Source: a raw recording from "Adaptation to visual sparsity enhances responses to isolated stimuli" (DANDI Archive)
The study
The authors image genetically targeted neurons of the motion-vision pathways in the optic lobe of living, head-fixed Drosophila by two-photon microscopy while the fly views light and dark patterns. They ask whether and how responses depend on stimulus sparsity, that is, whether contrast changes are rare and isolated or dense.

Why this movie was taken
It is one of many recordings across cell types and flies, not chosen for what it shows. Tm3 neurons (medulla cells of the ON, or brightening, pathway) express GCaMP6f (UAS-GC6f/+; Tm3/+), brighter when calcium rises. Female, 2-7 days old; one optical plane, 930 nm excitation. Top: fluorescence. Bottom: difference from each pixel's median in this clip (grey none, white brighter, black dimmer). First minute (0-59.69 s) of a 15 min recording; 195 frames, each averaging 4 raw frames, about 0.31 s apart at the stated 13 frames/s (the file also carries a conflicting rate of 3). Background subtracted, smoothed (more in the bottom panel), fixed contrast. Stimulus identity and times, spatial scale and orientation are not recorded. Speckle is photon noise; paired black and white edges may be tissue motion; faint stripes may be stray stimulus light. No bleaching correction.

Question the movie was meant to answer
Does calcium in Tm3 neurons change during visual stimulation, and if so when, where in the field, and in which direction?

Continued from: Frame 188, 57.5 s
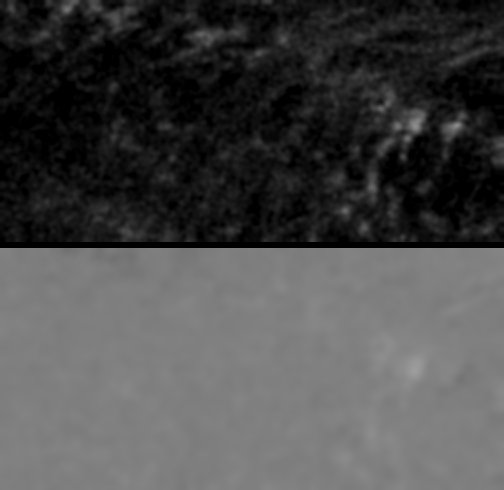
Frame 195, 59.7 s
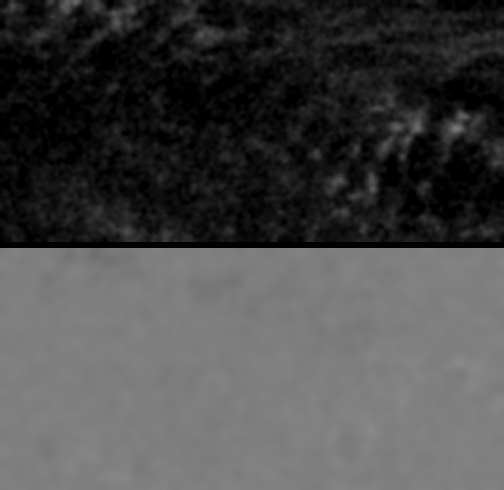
The Tm3 population returns to rest, interrupted by one small local rise beside the dark gaps. The inner rod loses its last excess by 58.2 s, so its surge lasted under two seconds. At 59.1 s it rises modestly again with the branch bordering the gaps, both about 45% above median, is already falling at 59.4 s and is near its median by 59.7 s. The outer rod stays steady, so weak drive to one or two columns is possible. However, the branch's outline turns from continuous to beaded as it brightens, so a focus shift probably supplies part of the signal.

Both edge clusters stay quiet, with weak dips that come and go; resting calcium below an active-period median, bleaching or focus could explain them.

Over the minute, Tm3 calcium changes mainly as brief increases, and several times it passes across the groups, sometimes from the edge side to the gaps and sometimes back. That is consistent with ON cells driven through neighbouring columns, but the polarity of the stimulus is not recorded, so a response to brightening is an inference. Suppression remains unproven, and without stimulus identity neither the link to a specific contrast change nor sparsity can be tested.

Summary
Tm3 neurons relay brightening signals. From other work, light hyperpolarises L1, which releases less inhibitory glutamate; Tm3 depolarises through a route that needs GluClα and also involves GABAergic inhibition, and answers light flashes transiently (PMC6845231). Calcium enters, and its terminals release acetylcholine, partly onto T4 (PMC5435463). Each cell views a small patch of the eye, so calcium maps where drive arrives.

Here, calcium was already raised at 0.0 s across many processes, peaked at 0.3 s, and largely returned to median by 3.7 s. A second broad rise peaked near 4.3 s. From 7.4 s, responses of several groups recurred roughly every 6 s, near 7.4, 12.9, 20.0, 26, 32.0, 37.5, 44.6, 50.2 and 56.3 s, with smaller local rises between them, including a set-back branch raised alone from 16.0 to about 18.5 s. The edge side led the gap side at 7.4, 20.0, 32.0, 44.6 and 56.3 s; the gap side led at 12.9 and 37.5 s. The population was near rest at 59.7 s. Small plane shifts probably altered some signals, most in the first frames.

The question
Largely answered for when, where and direction. Tm3 calcium changes, mainly as brief increases of tens to several hundred percent lasting about one to three seconds. They occur in the edge clusters, the gap-side processes and, more weakly in absolute signal, the middle, often in turn, so a global light or laser change cannot explain them all. A Tm3 recording from another fly shows broad rises at nearly the same times (correlation of whole-field signals after the opening 0.78 without any time shift) and the same changes of spatial order at about 12.9, 32, 37.5 and 56.3 s. A shared stimulus sequence is therefore the likely driver. A third Tm3 fly matched only weakly (0.39), so this is not shown for all. Decreases are not established: edge and gap processes rest about 20-25% lower in the second half-minute than in the quiet parts of the first, and neurites that never respond lose about 5%, so bleaching probably explains only part; a slow return from early activity or focus could explain the rest. No brief fall below the local resting level stands out from noise. Stimulus identity is not recorded, so neither the contrast polarity nor the effect of sparsity can be tested.

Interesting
1. The order of the groups reverses between events, so fixed response delays cannot produce it. Brightening that crosses neighbouring columns in opposite directions could; local brightenings in turn are the main alternative. Confidence is high for the reversal, moderate for a shared stimulus and low for a moving edge. Test: align these times with the stimulus record, map receptive fields, and image faster.

2. The strong edge cluster outlasted the gap group after the second response and less clearly after the first, but recovered within about a second of its 37.8 s peak. Longer input or larger calcium loads may set its duration, rather than fixed slow clearance. Confidence is low to moderate, given saturation and movement. Test: unsaturated traces after flashes of varied duration, with voltage imaging.

3. The opening response engaged more processes than any later one and left a long tail. Tm3 or its inputs may adapt, or laser onset may have added to the first stimulus. A third fly also opened with its largest response, but the fly whose timing matched did not, so confidence is low. Test: repeat identical flashes after different rest periods, with a structural marker to correct for plane shift.

